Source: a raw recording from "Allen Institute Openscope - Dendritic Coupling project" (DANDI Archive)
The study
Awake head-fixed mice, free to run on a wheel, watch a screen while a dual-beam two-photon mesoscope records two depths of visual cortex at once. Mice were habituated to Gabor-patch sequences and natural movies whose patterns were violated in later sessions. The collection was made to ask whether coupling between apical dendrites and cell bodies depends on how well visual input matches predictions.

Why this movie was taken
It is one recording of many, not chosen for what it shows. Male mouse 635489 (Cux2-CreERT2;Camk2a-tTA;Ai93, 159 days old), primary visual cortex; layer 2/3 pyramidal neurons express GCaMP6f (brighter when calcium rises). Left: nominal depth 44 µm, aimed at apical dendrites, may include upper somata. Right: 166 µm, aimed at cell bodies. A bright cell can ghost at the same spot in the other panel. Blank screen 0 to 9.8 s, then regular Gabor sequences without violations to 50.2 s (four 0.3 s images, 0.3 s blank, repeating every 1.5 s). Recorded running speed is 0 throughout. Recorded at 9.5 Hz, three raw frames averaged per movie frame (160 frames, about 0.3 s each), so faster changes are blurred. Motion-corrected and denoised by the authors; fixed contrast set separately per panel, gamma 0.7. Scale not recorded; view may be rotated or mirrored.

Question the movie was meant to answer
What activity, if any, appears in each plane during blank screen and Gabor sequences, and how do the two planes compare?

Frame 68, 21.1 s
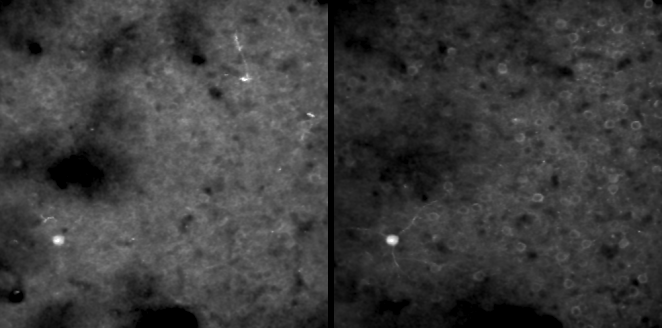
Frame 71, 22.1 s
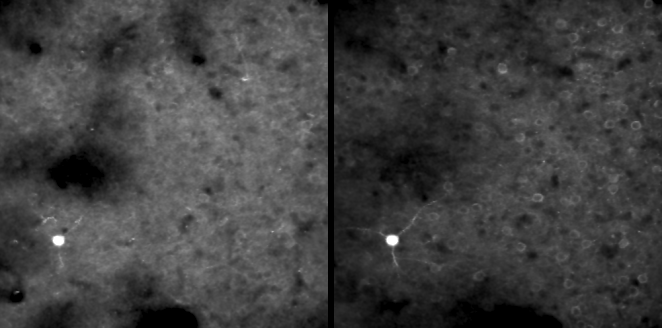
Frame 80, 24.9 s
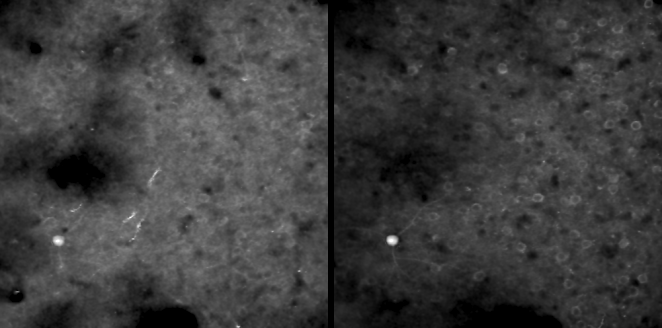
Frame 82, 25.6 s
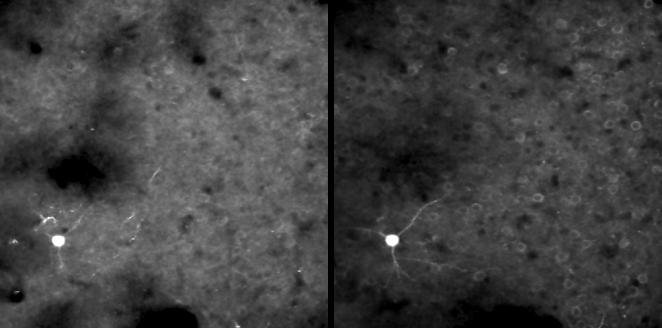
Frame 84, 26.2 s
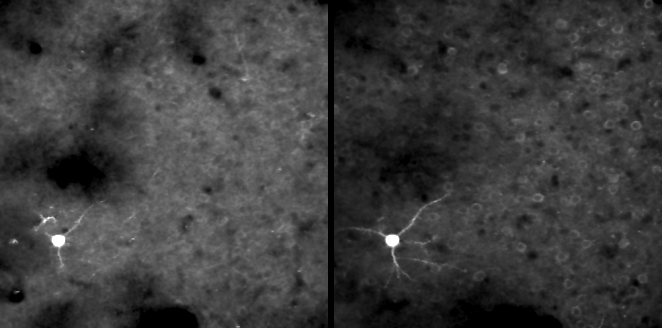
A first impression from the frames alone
The deep spot under the tree's node accompanies full floods but was almost absent in the partial event. Seen, as measured in the earlier notes: the deep spot is present in the full floods from 29.0, 37.6 and 46.7 s. It was nearly absent at 21.1 s, although the shallow node was then almost as bright as at 29.0 s. A fixed-fraction ghost should follow the node. Inference: part of the spot may be the ascending trunk, engaged when spikes or a regenerative event involve the whole tree but not during a tuft-restricted event. If so, this is the movie's most direct candidate for variable coupling across depth in one cell.

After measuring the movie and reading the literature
Deep spot is probably bleed-through, not coupling
The deep spot under a bright shallow dendrite tree is probably faint bleed-through of the tree, and the evidence that it truly goes missing in one small event is too weak to show a change in how the cell's parts are coupled.

The tests that would settle this, raw undenoised frames and one beam blocked, cannot be run here. What follows concerns one tree, three full floods and one small event.

A branching tree in the shallow plane of mouse visual cortex lights up fully three times, and a compact spot appears at the same position about 120 um deeper in 3 of 3. The first reader saw the spot nearly vanish in a smaller event at 21.1 s and suggested that part of it is the cell's trunk, silent when only the tuft is active.

The spot is weak in that event, not absent: 202 raw units against a null sd of 37. The statement that the shallow node was almost equally bright rests on pixels at the display ceiling. On unclipped flank pixels the small event has a lower deep-to-shallow ratio than all five flood frames compared, but no difference reaches 3 sd (z 0.9 to 2.5). That is suggestive at best.

The trunk reading is not needed. The deep panel holds a faint copy of the tree, horizontal branches included, aligned within one pixel. Bleed-through between paired planes, which the record warns of, gives that picture. Away from clipped pixels the node's ratio in floods overlaps that of a side-branch swelling, so there is no shown extra signal at the node.

How unusual is the small event? Of 89 shallow-dominated peaks elsewhere in this movie, 45 have a ratio of 0.08 or less, the small event's value. The floods are high instead. Ratios can differ between events of one site: 4 of 20 repeat sites here exceed 3 sd, three of them away from the tree, including a soma (0.07 to 0.28). But 16 of 20 do not, and in the other movies only 6 of 101 do. Variable bleed-through is therefore seen at a few sites, not general. Its cause is untested; my earlier idea that it is low at onset failed (23 of 47).

Could processing have made this? The display ceiling demonstrably distorts the comparison. The authors' denoising, panel-by-panel motion correction and three-frame averaging might alter brief weak signals; none was tested. Fifty seconds give only one small event.

The same tree and deep copy were found in 1 of 4 other movies, 12 days earlier. A smaller event there also lacked a clear spot, which favours the first reader, but the node clips.

The nearest paper opened, PMC6974354, already reports small branch-specific tuft events in layer 5 cells. No source paper was found. Nothing biological is left as new. I put bleed-through at about 78% and an added trunk signal at about 10%.

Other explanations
1. Ghost plus a real ascending trunk engaged only in floods (about 10%). For: f68 lowest of 6 flank comparisons; spot recurs under the node 12 days later. Against: no node excess over branch ghosts; no flank difference reaches 3 sd; a ghost recurs there too.
2. Constant-fraction ghost, with clipping and noise making the whole contrast (about 8%; overlaps the lead explanation). For: every flank z is below 3, f68 against f120 is 0.9. Against: 3 sites away from the tree vary by more than 3 sd, and 5 of 5 comparisons point the same way.
3. Unrelated deep structures at the same place (about 4% as main cause). For: subtraction leaves deep-only spots at (229,20), (239,115), (243,86) and (247,65), the third close enough to contaminate f120. Against: the spot follows 3 of 3 floods.
4. Motion between planes: shifts 0-1 px; unlikely.

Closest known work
Nearest: PMC6974354 (passages opened), L5 V1 cells imaged in two planes. Same: branch-specific events are rare and limited to small amplitudes; coupling depends on amplitude. Differs: L5, semi-simultaneous planes, nearly all tuft events seen proximally.
PMC12956299 (passages opened): multiplexed mesoscope, leakage modelled as constant linear mixing and to be checked per sample. Differs: other instrument and data.
PMC10860604 (passages opened): same programme, different neurons for the two compartments; cites Smith 2013 and Kerlin 2019 for local L2/3 events (neither opened).
Left as new: nothing biological; only a local caution that ghost ratio in this movie is not reliably constant.

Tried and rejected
Corrections to my first draft: the f68 against f93 difference is z 2.3, not about 3; low ghost gain at onset is rejected (23 of 47); the comparison soma was free of clipping only in its later event, and its f20-22 values use unclipped pixels while 50, 7 and 2 neighbours clipped.
Other results against or unclear: first survey gave slightly lower rising than falling ratios (0.09-0.11, 0.13-0.14), not upheld by event pairing. Floods open at node ratios 0.20 (f93), 0.13 (f120), 0.07 (f149), so 1 of 3 resembles f68. Small unclipped sets reach 0.40 at the node (f126, 8 px) and 0.72 at the side branch (f149, 3 px). Deep core/flank at f123 is 6.8 against 3.5 in the shallow panel, where 7 core pixels clip. Branch pixels gave 0.22, 0.12, 0.23 at f67-69 against node 0.11, 0.08, 0.10, but branch R was already 57 at f66 and did not rise, so baseline drift is likely. Ghost subtraction leaves a node residue at peaks, uninformative because the node clips. Earlier session: one smaller event (f92) had spot 14, sd 21, despite branch L 286; larger f155 and f160 had 86 and 208 for 386 and 626. That is in the direction of the first reader's claim, but the node clips.

